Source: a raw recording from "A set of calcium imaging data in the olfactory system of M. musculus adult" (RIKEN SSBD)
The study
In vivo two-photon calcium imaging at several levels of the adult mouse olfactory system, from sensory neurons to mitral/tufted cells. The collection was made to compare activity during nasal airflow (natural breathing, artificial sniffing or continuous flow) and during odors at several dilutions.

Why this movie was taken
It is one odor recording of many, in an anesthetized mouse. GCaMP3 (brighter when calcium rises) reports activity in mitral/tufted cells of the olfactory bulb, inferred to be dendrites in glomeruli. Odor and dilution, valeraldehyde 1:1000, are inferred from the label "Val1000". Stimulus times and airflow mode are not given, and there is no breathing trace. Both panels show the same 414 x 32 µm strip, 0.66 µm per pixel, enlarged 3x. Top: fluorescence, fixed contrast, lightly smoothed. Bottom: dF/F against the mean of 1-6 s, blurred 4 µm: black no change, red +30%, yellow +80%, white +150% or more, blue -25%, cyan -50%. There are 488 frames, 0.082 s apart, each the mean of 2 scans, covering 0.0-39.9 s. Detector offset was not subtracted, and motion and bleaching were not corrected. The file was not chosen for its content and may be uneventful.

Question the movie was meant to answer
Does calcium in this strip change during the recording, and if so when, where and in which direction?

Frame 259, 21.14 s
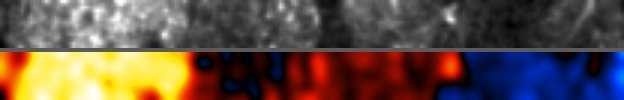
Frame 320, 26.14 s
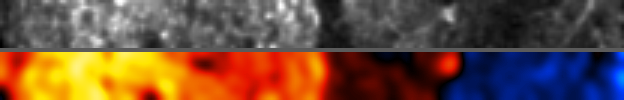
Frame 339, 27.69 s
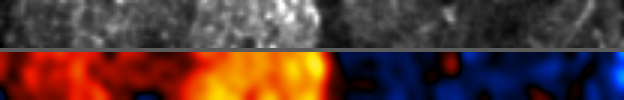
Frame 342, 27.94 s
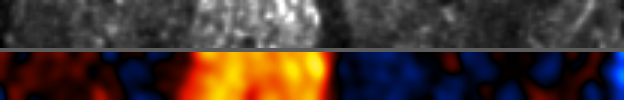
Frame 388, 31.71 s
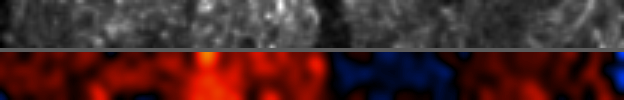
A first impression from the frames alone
A glomerulus silent at odor onset becomes most active as its neighbour switches off. Seen: this tuft is below its 1-6 s mean at the neighbour's onset (16.06 s). It ramps to about 20% above its mean by 25 s, steps to 35-40% at 26.05-26.14 s and reaches about 60% near 28 s. Both steps coincide with drops next door, and raw fluorescence brightens. It levels off from 27.77 s while the neighbour is still falling, holds to about 28.8 s, then decays over several seconds. Inference: this looks like an off response with a ramp before it. Release from lateral inhibition fits the two steps. It does not easily explain the ramp, the plateau or a peak far above baseline, so the tuft probably also has its own excitation: slow receptor input, relief of receptor antagonism as odor clears, or rebound firing. The joint steps could instead reflect one change in odor or airflow delivery reaching two receptor types in opposite ways.

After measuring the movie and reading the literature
Smell input stops; a quiet neighbour lights up
In one recording from one mouse's smell centre, a cluster of nerve endings that did not respond when an odor arrived grew slowly active, then jumped to its peak within two seconds of the strongly driven cluster beside it starting to switch off.

What is missing comes first: there is one trial per odor, no blank, no valve or breathing trace, and no imaging of sensory terminals. That the late rise is locked to odor end, and its cause, are therefore untested.

Glomeruli of the olfactory bulb each gather one type of odor receptor, and GCaMP3 in mitral/tufted dendrites reports their output. In this strip valeraldehyde strongly drives the left glomerulus from 16.06 s. The next one, beside the dark gap, does not respond then: its mean stays about 11% below the 1-6 s baseline, a level it had reached before odor. Its breathing-locked ripple, however, falls to 0.37 from at least 1.25, hinting at real suppression.

From 18.35 s it climbs to +17 to +19% by 24-25 s. At 26.14 s it steps up in the same frame in which its neighbour departs downward, and again at 27.4-27.8 s as the neighbour collapses. It peaks at +58%, or 78% above its own pre-odor level, holds to about 28.8 s and decays over several seconds. The same detector finds such a rise in 1 of 132 other windows of this movie, and the image moves by no more than 0.1 px across the steps. A 2 px drift after odor onset does weaken exact values of the ramp.

In benzaldehyde, a more distant glomerulus is driven and the left neighbour has no offset step. The glomerulus of interest dips, recovers and departs upward at 26.22 s, reaching +14%. This matches in timing, in 2 of 2 movies, but its size is within ordinary excursions, its dip begins before the driven glomerulus responds, and its ripple does not shrink. It leans toward odor end as the cue, without proving it.

I accept the observation and partly accept the interpretation. The overshoot and the changing relation to the neighbour favour the glomerulus's own sensory input or rebound. Against that, the same-frame steps, the -0.97 correlation during odor and the onset loss of ripple are what lateral inhibition predicts, so I hold my reading at about 55%. A selective airflow effect is not excluded.

The nearest opened paper, PMC4219419, reports occasional OFF and slowly growing responses in mitral cells. PMC3578271 shows OFF juxtaglomerular cells with the duration test lacking here, and PMC8059884 shows facilitating and suppressed glomerular input. What is left is a single example of a whole glomerulus mirrored against its neighbour. The source paper was not readable, and its Fig. S3B may plot this trace.

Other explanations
1. Release from lateral inhibition as main cause (about 28%). For: same-frame opposite steps; r -0.97 in odor; ripple 0.37 at onset against 1.25 or more before. Against: overshoot above the pre-odor level, when G1 was unstimulated; slope changes between epochs; benzaldehyde step without an adjacent driven glomerulus, though that step is weak, and longer-range inhibition from G4 is possible.

2. Airflow or breathing change at valve switching (about 10%). For: no airflow trace; benzaldehyde G2 dips just before G4 responds. Against: breathing-band frequency 2.96-3.23 Hz throughout the main movie; at 26.14 s neither G3 nor G4 steps (G3 falls from 26.87 s).

3. Focus or lateral drift (about 4%). For: 2 px drift and changed texture after 16 s, which may bias the ramp and the percentages. Against: displacement 0.1 px or less across the steps; G2 texture at peak correlates 0.95 with later epochs.

4. Spontaneous fluctuation (about 3%). For: G2 drifted 11% before odor and the detector fires upward once in 132 other windows. Against: both main steps exceed all pre-odor steps.

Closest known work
Nearest: PMC4219419 (opened by passages). Mouse bulb two-photon odor imaging: mitral cells 'occasionally showed off-responses' and many responses peak late or grow; none in almost 1000 external tufted cell-odor pairs. Same: response types. Differs: single cells. Left as new here: only that a whole glomerular tuft does it, mirrored in the same frame against a driven neighbour, in one trial.

PMC3578271 (opened by passages): juxtaglomerular OFF neurons, latency following stimulus duration. Same: calcium rise at offset in the glomerular layer. Differs: another cell class, and it has the duration test missing here.

PMC8059884 (opened by passages): glomerular glutamate input to mitral/tufted cells can facilitate, be suppressed (7.2%) or be biphasic (3.5%); calcium suppression is nearly always accompanied by glutamate suppression. Same: ramp and suppression at glomerular level. Differs: no offset overshoot in the passages read.

PMC6397952 (opened by passages): some mitral/tufted cells signal concentration decrements. Differs: spikes and concentration steps.

PMC3610170 (opened by passages): apparent offset responses can come from sniff bursts in awake mice; bears on rival 2.

PMC7335155 (opened by passages): receptor antagonism in mixtures; background only.

PMC5719977, PMC4585128 (opened): no match to the words searched.

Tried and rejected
Light spill from G1: rejected, no G2 rise at G1 onset. Duplicate frames and gray saturation: none or small. Drift as cause of the steps: rejected, 0.1 px or less across them; drift over the ramp is real. Global breathing change: frequency steady. Fixed inverse dependence on G1: slopes differ. Chance detection: 1 upward G2 event in 132 overlapping windows in the main movie, 0 of 132 in benzaldehyde, but the benzaldehyde amplitude is ordinary. Which of G1 and G2 moves first: unresolved within one 0.08 s frame. Separate G2 compartments: all sub-regions ramp and step, right side ramps more, border mixing uncontrolled.

Processing: 2-scan averaging sets the time limit; 4 µm blur and bilinear-looking enlargement can mix borders but cannot create opposite steps 80-100 µm across. The 1-6 s baseline makes the late peak look smaller than against immediate pre-odor. Gamma, contrast and the unsubtracted offset alter percentages, not timing. The strip shows one plane, so activity outside it is unseen.

